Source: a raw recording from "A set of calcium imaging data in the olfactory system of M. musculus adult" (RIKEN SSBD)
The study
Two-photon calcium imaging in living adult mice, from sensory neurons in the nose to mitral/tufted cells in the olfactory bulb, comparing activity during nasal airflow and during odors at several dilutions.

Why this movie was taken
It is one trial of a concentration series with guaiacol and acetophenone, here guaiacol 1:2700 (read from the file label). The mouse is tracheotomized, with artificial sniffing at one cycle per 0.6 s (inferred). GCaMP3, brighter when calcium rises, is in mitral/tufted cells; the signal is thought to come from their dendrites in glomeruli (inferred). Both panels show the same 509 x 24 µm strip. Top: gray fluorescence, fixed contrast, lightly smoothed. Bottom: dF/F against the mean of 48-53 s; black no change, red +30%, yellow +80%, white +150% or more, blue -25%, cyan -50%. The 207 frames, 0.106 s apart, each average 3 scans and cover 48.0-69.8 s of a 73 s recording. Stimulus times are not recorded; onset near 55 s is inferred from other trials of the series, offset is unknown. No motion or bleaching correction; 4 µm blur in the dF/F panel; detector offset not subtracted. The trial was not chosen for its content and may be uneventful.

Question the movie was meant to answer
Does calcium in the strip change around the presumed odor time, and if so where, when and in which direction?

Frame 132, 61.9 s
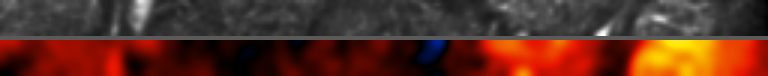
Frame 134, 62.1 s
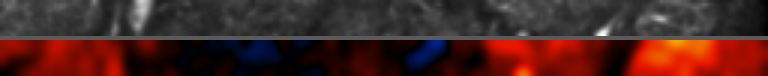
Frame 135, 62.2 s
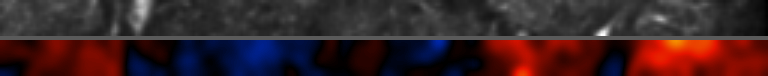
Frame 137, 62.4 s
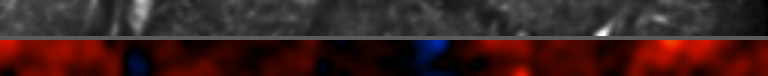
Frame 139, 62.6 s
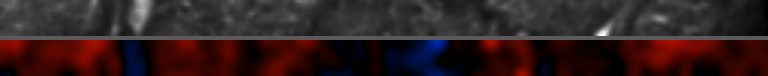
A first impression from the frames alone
Post-odor sniff swings grow for about 6 s instead of decaying like a rebound. Seen: upswing peaks are about 3% at 61.9 s, 10% at 62.5 s, 14% at 63.1 s and 15-20% at 65.6-68.5 s, against about 6% before the odor. Troughs also rise to near baseline. Known: a simple post-inhibitory rebound should be largest just after release and then fade. Inference: a slowly developing gain change is possible, such as prolonged disinhibition, recovery or potentiation of airflow-driven input. The thick profile next to it brightens over the same seconds, so a slow depth change is a serious rival.

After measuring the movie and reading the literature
Sniff signal steps up after odor, selectively
In all five odor trials from one mouse, one patch of the olfactory bulb answered plain-air sniffs 1.25 to 1.7 times more strongly for at least 7 seconds after the odor ended than before it; the change came as a quick step, not the slow growth first described, and its cause is untested.

No clean-air trial or depth reference exists for this strip, so cause and focus cannot be settled. What can be measured is whether the sniff rhythm is larger after odor, and whether it keeps growing.

Mitral/tufted calcium here follows each artificial sniff even in plain air. In the territory right of the thick profile, the swing was 21% before guaiacol, 8% during it and 29% afterwards. This increase appears in 5 of 5 trials, ratio 1.25-1.67, and 10-12 of 12 later cycles exceed the pre-odor maximum.

The six-second growth does not hold: swing growth beyond 2 SE appears in 0 of 5 trials, and in two acetophenone trials the swing declines. The same measure finds an injected doubling in 5 of 5. In the reader's movie, peaks do climb over the first four or five cycles (slope +0.83±0.39 %/s from 62.2 s) but are flat from 64 s (+0.03±0.49). That climb is largely recovery of the mean; stills at mixed sniff phases stretched it.

Processing is an unlikely source: there is no clipping in this region, the step persists without gamma correction, and three-scan averaging and blur apply equally before and after. The excerpt ends before any return to baseline. Drift is less securely excluded: fine structure changes slightly, and in the reader's movie the thick profile's mean tracks this region's mean (r 0.75), though not in the other four.

Selectivity argues for biology. The left region stays near its earlier swing (0.84-1.08) and excited region C falls to 0.34-0.47 in 5 of 5. But reduction is not general to excited regions: E falls in 4 of 5, D in 0 of 5.

The mechanism is untested. Rebound is unfavoured because less suppression goes with more gain (r 0.91, n=5, confounded by odor and order). Against a pure gain change, the ratio also ranks with the post-odor mean, as a supralinear indicator or thresholded drive would predict; one left-region comparison opposes this only weakly. Disinhibition is possible, but work linking suppression to reduced glutamate input weighs against it. Residual odor is not excluded.

The nearest paper opened reports adaptation of odor-excited glomeruli. What may be new is a lasting increase in plain-air sniff signal in a different region, seen in one mouse. The likely source and the 'odor afterimage' paper could not be read, so novelty is uncertain.

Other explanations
1. Supralinear GCaMP3 or thresholded drive on a raised mean (about 30%). For: B's ratio ranks with its post-odor mean over the five trials (means 24.2, 15.7, 18.0, 11.7, 13.4% with ratios 1.67, 1.49, 1.48, 1.25, 1.37); within trials swing and mean correlate, r 0.31-0.71. Against: A in Gua2700 at +13% mean has swing 16.4 against 14.9%, only one trial and another region.
2. Depth drift (about 15%). For: thick profile rises 1.3-3.8 %/s; its mean correlates with B mean at +0.75 in Gua2700, the reader's movie; small structural changes. Against: that correlation is -0.09, -0.03, +0.04 and -0.58 in the others; with B swing it is -0.32 to +0.24; across trials thick mean and B ratio give r -0.32, n=5; C falls and A stays while B rises.
3. Residual odor (about 15%). For: E stays at +174% after Gua100; acetophenone gives larger gains; B swing recovers during acetophenone (a check plot). Against: 9-fold dilution moves the ratio only 1.67 to 1.48; Gua100 gains less than Gua2700.
4. Post-inhibitory rebound (about 10%). Against: a plateau for about 7 s; trials with less suppression of B's mean show more gain (r +0.91, n=5, confounded with odor and trial order); A in acetophenone is suppressed to -13% mean and 2-3% swing but shows no gain. A is not suppressed in mean in guaiacol (0, -3%). Acp declines are in the direction of a fading rebound.
5. Global airflow change (about 5%). Against: A and C do not rise.
6. Disinhibition versus potentiation: not separable here.

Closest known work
Nearest opened: PMC4585128 (Ogg 2015, passages). After 30 s odor, glomerular responses to that odor fall to about 70% for minutes, attributed to peripheral adaptation. Same: lasting reduction after odor. Left as new: a lasting increase of plain-air sniff signal in another region, shown in one region of one mouse.
PMC8059884 (passages): suppressive MT calcium mostly accompanies suppressed glutamate, giving little support to lateral inhibition of MT cells; no offset amplification in passages read.
PMC3610170 (passages): apparent offset responses from sniff bursts in awake mice; sniff rate here is fixed.
PMC7378796 (passages): sniff-locked OSN and MT signals; no odor aftereffect seen.
PMC4672005 (passages): MTC adaptation over sniffs during odor; post-odor gain not seen.
PMC5719977 (opened, passages uninformative; abstract): adaptation to background odors.
PMC3761593 (Patterson 2013, 'odor afterimage'): not openable; may be closer than any of these.

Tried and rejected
Six-second growth from single stills: not supported by all-cycle measures. Phase shift of B: apparent -6 to -43 degrees is mostly shared with A; B relative to A moves 3 to 22 degrees, up to about 37 ms, below one frame. Phase-correlation registration failed on a library error, replaced by grid search. Opposite-sign rule for all excited regions: rejected because D does not fall. Weak B cycle near 65.6 s in Gua100: one event, A and E do not fail with it; not pursued. A's mean falls 2.4-2.6 %/s after guaiacol and its ratio in Gua100 is below 1 [0.75-0.95], so A is an imperfect control.

